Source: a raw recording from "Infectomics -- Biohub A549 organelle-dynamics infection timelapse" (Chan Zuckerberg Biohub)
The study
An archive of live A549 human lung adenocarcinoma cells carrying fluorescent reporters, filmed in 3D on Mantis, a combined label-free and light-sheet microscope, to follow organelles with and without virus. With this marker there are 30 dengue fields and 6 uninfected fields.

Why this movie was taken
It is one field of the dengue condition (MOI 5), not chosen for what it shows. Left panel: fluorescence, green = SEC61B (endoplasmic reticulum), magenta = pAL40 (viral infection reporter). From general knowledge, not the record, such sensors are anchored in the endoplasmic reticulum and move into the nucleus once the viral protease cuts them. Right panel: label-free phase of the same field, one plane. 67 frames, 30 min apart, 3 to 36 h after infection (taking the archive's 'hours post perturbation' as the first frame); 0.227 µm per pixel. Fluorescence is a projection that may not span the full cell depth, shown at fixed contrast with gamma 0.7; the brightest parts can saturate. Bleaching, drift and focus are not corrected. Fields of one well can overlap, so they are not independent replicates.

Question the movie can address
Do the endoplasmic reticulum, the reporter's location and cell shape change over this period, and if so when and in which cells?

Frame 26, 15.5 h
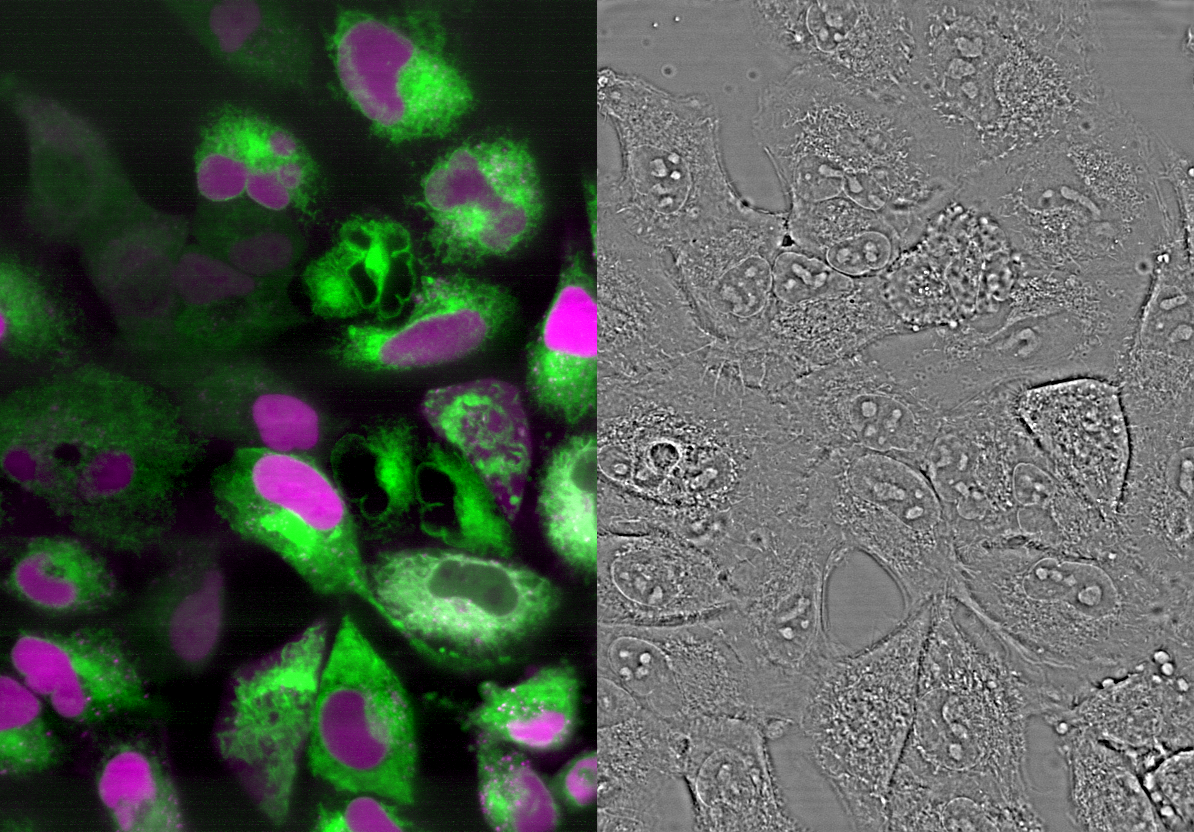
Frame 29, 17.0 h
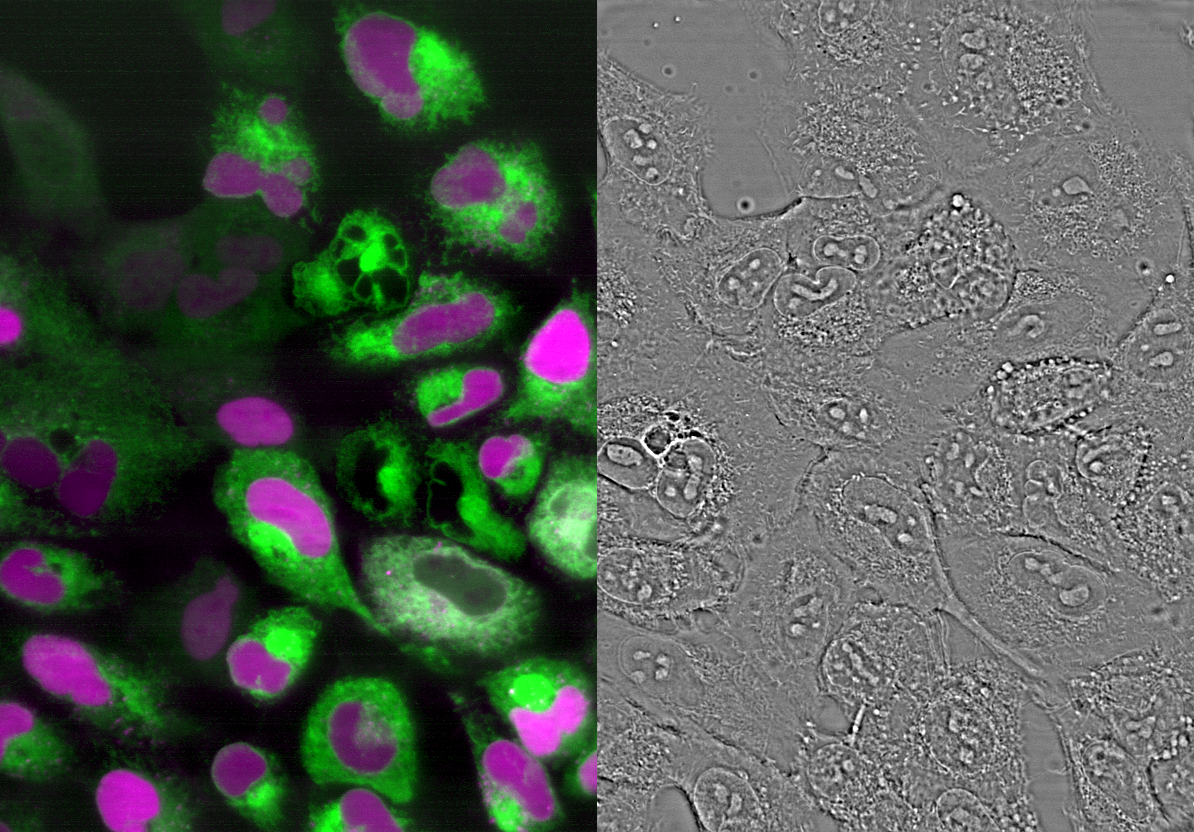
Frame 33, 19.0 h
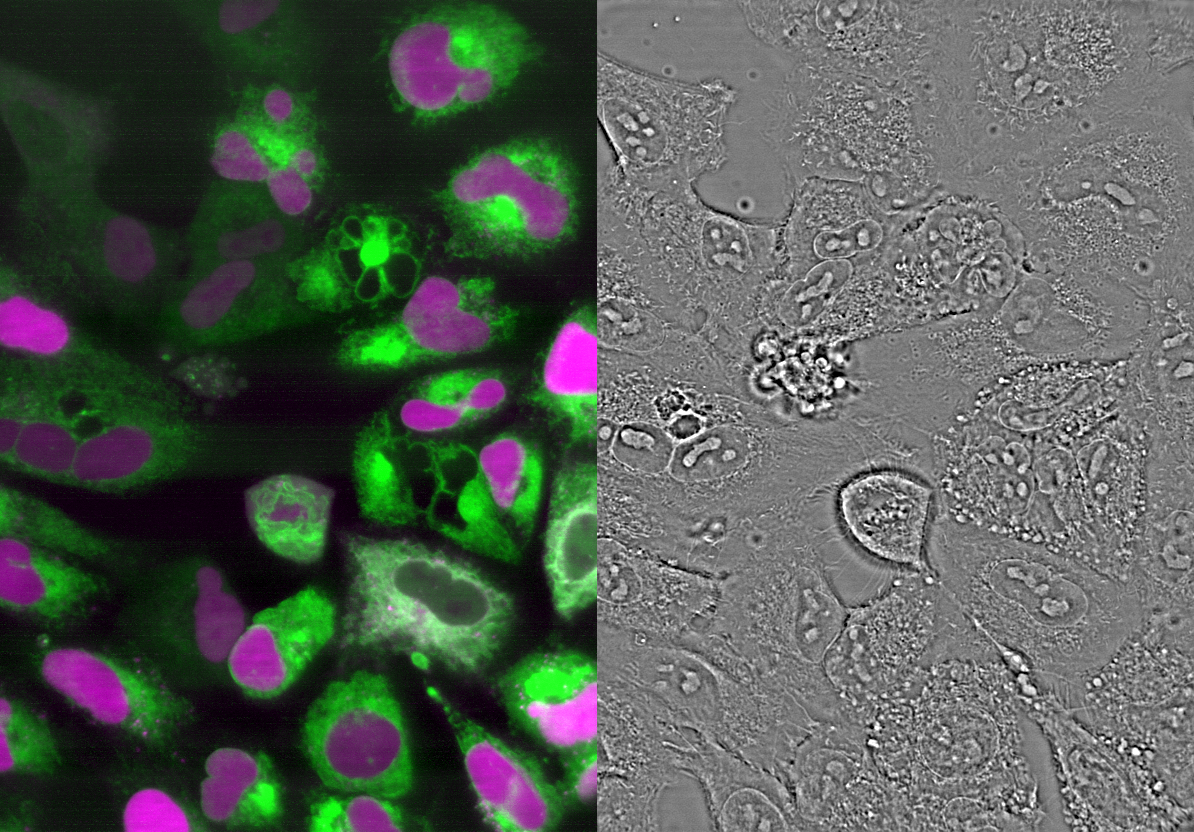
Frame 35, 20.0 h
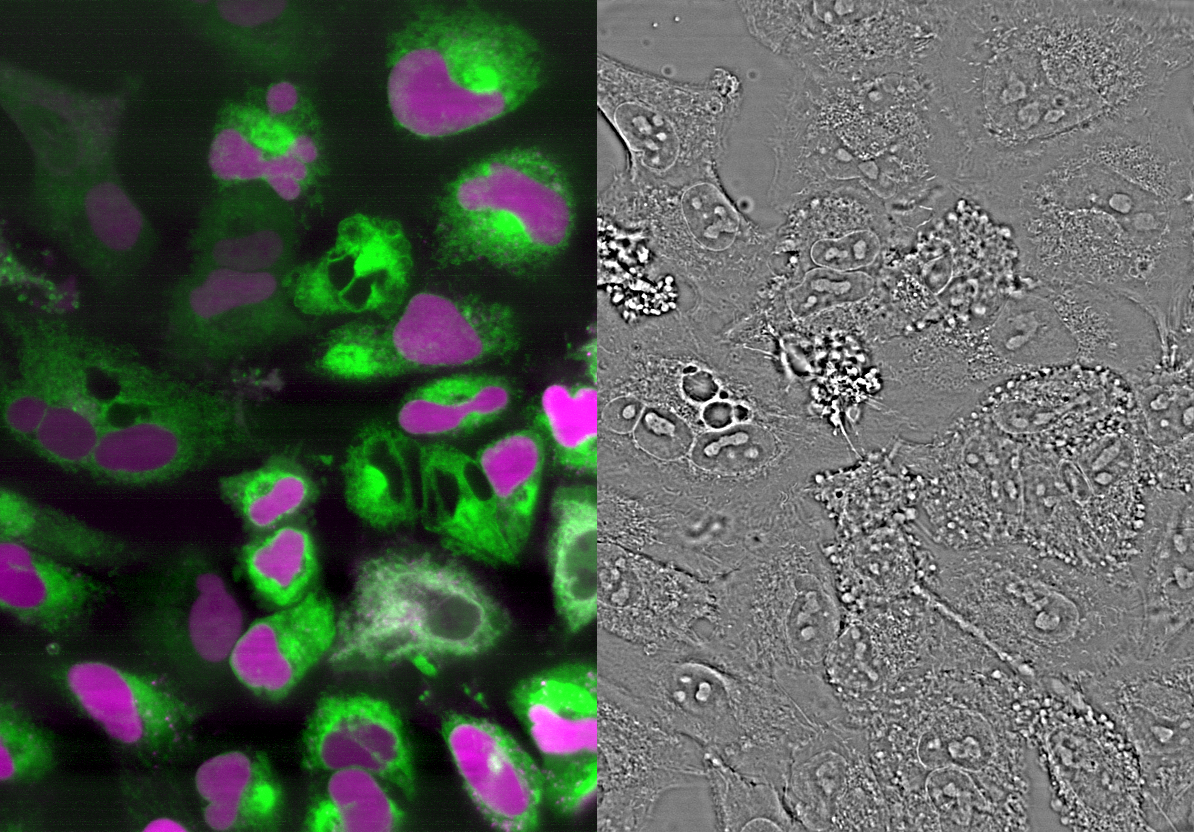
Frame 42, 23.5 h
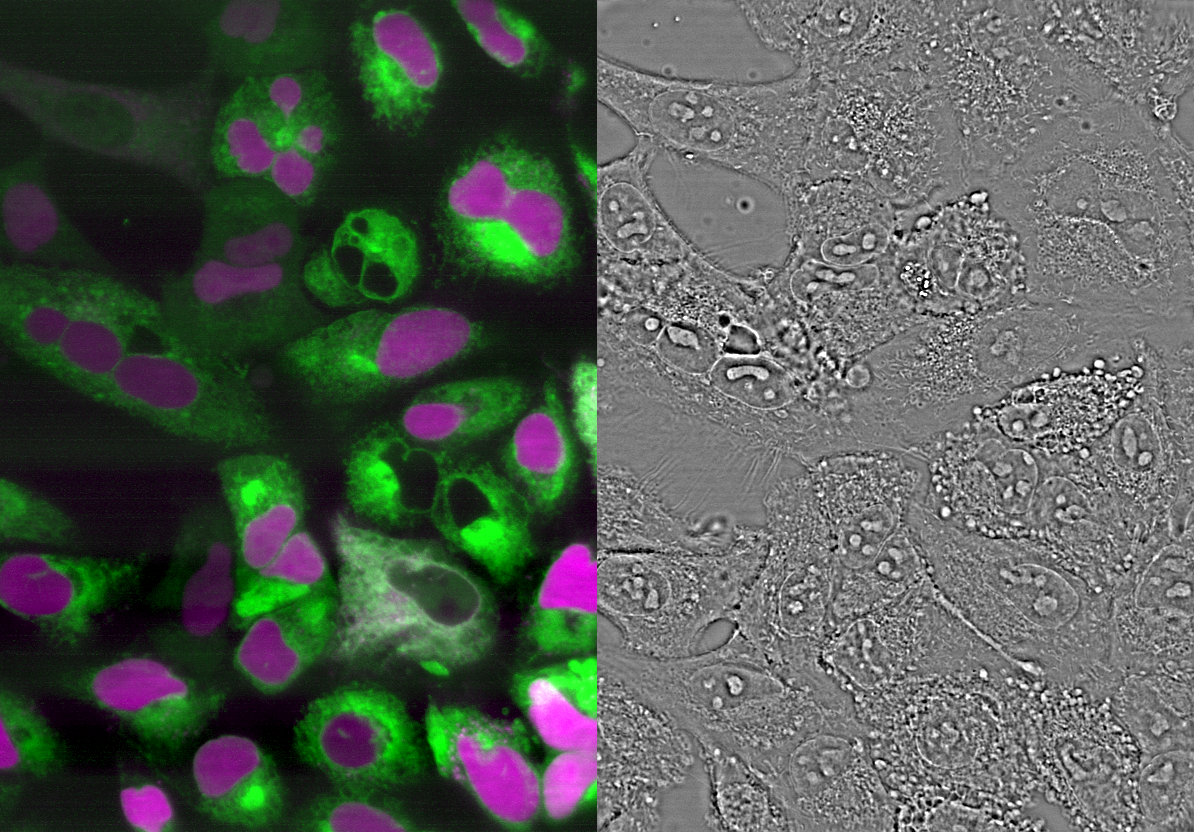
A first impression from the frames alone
After reporter release, dividing cells seem to re-form their ER as a compact mass beside the nucleus. Seen: reporter-releasing cells that divide after about 15 h repeatedly give daughters with a very dense SEC61B mass against an indented nucleus (17 h, by 22 h, 23.5-26 h, 26.5 h onward). Daughters of the early right-hand division respread lacy ER within about an hour, and the late-dividing pale daughters have open ER by 30 h. So recent division alone is a poor explanation. Known: dengue reorganises perinuclear ER. Inference: mitosis may expose a failure to re-extend ER once viral protease is active. Counterexample: the central daughters compact too, with no visible reporter and unknown infection state.

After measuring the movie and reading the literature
Dengue-infected cells clump their ER, dividing or not
In dengue-infected cells the endoplasmic reticulum often gathers into a dense lump beside the nucleus; daughters of late divisions show it well, but by eye all five tracked mother cells had dense ER there before dividing and one cell formed a clear lump without dividing for about 13 hours, so division is not needed for it.

No viral marker was filmed, so the cause of the ER lumps cannot be tested here; what can be tested is whether they need division.

Cells that have released the dengue reporter and then divide do give daughters with a dense lump of endoplasmic reticulum (ER) against the nucleus, in all four lineages named. All six daughters measured score above their mothers in local contrast, which favours the reader. But the mothers are mostly clipped by the display, and by an area measure that tolerates clipping, the two best-readable lineages show no gain.

The proposed reason is not supported. By eye, five of five mothers already have dense ER beside the nucleus before dividing, for example the spindle cell through frames 20-31, before division at 34. By area it is four of five. In the lower cell it is an arc rather than a ball.

The most telling cell is an early-born daughter used as the "normal" comparison. Seen at every frame from 5 to 44 it never divides, yet a sharp lump stands beside its nucleus from frame 31, after its nucleus gains reporter. Its sister also gains dense perinuclear ER but is unclear later. The comparison therefore mixed division with time since infection. In one late daughter the lump tightens over hours, and in another it vanishes within one frame interval.

Other wells agree in part. Dense ER spots climb from about 10 h here and in D3, where reporter is also released, and stay low in D2, where it is not, despite late divisions. A late D3 division without release gives two lacy daughters. After release in D3, only one of two daughters exceeds its mother.

Several measurements cut against me. The early-born cell's ratio later falls back to 1.7. Both early sisters already had broad ER clusters soon after birth, and the area test cannot tell those from later lumps. The count of dense patches beside released nuclei rises here, from 4 of 11 to 15 of 19, but not in D3. Two unreleased daughters score like some lumps. Bright central cells compact without visible reporter.

The likeliest cause is the known concentration of ER into a perinuclear compartment by flaviviruses (PMC10754076), with perinuclear ER rising alongside a cleaved dengue reporter (PMC9640912). That is inference. Projection and clipping could alter apparent size and contrast but not explain presence, since D3 lumps are unsaturated. The record has no paper. What I did not find in print is how such lumps behave through mitosis; unsaturated stacks with NS4B or dsRNA labelling would test it.

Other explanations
(a) Mitosis exposes a failure to re-extend ER (about 5% as main cause). For: 6 of 6 main-movie daughters score above their mothers. Against: dense ER already in 5 of 5 mothers; E1; 1 of 2 in D3; slow tightening; one daughter's mass disperses.
(b) Division sharpens an existing mass because daughters are small (about 45% as an add-on). For: the same 6 of 6. Against: clipping in mothers; no area gain in the two best-readable lineages; D3 equivocal.
(c) Ordinary juxtanuclear ER (about 15%). For: early unreleased E1/E2 and two unreleased daughters have broad clusters. Against: those are broad and textured, not the sharp masses seen later; 3 of 4 D2 daughters score low.
(d) Light damage or dying cells (about 10%). For: vacuoles in lower daughters, E2 breaks up at frame 44-46. Against: D2, filmed alike, has few masses.
(e) Display or projection (under 5% for presence, substantial for size of ratios). D3 masses are unsaturated.

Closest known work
Nearest: PMC10754076 (opened, passages only; abstract): live imaging shows flaviviruses gathering ER clusters into a perinuclear main replication compartment. Same: progressive perinuclear ER mass. Differs: Zika in the passages read, clusters hardly ever divide and the trend is called irreversible; no text on mitosis turned up for the words searched.
PMC9640912 (opened, passages only): protease-cleaved dengue reporter plus ER marker; perinuclear ER signal rises over time and correlates with nuclear reporter. Same principle and correlation. Differs: intensity only; no mitosis or daughter-cell text found.
PMC7708840 (abstract only): Zika dense tubular matrix in central ER. PMC11915877 (abstract only): JEV NS1 concentrates perinuclear ER. PMC13337110 (abstract only): normal ER redistribution in mitosis.
Left as new: only the behaviour of such masses through mitosis, in a few lineages.

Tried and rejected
Needed but not runnable: viral marker, protease-blocked control, unsaturated stacks. Peak over whole-cell median: poor, early saturation and neighbours. Local ring ratio: useful but scores some open cells 2.2-2.3. Area above 2x median, run to escape clipping: does not separate broad early clusters from sharp late masses, so it tests presence only. Automatic count beside released nuclei does not exclude recent daughters. Positions hand-clicked and interpolated; only E1/E2 were checked at every frame. D2 nuclei are not masked, which inflates its ratios. C2/C4 fields are sparse, row C, weak controls. Bleaching and falling saturation favour higher ratios later. Projection could overlay a folded sheet or neighbour (E2's late lump) and one vanishing mass could partly be a focus or depth change.

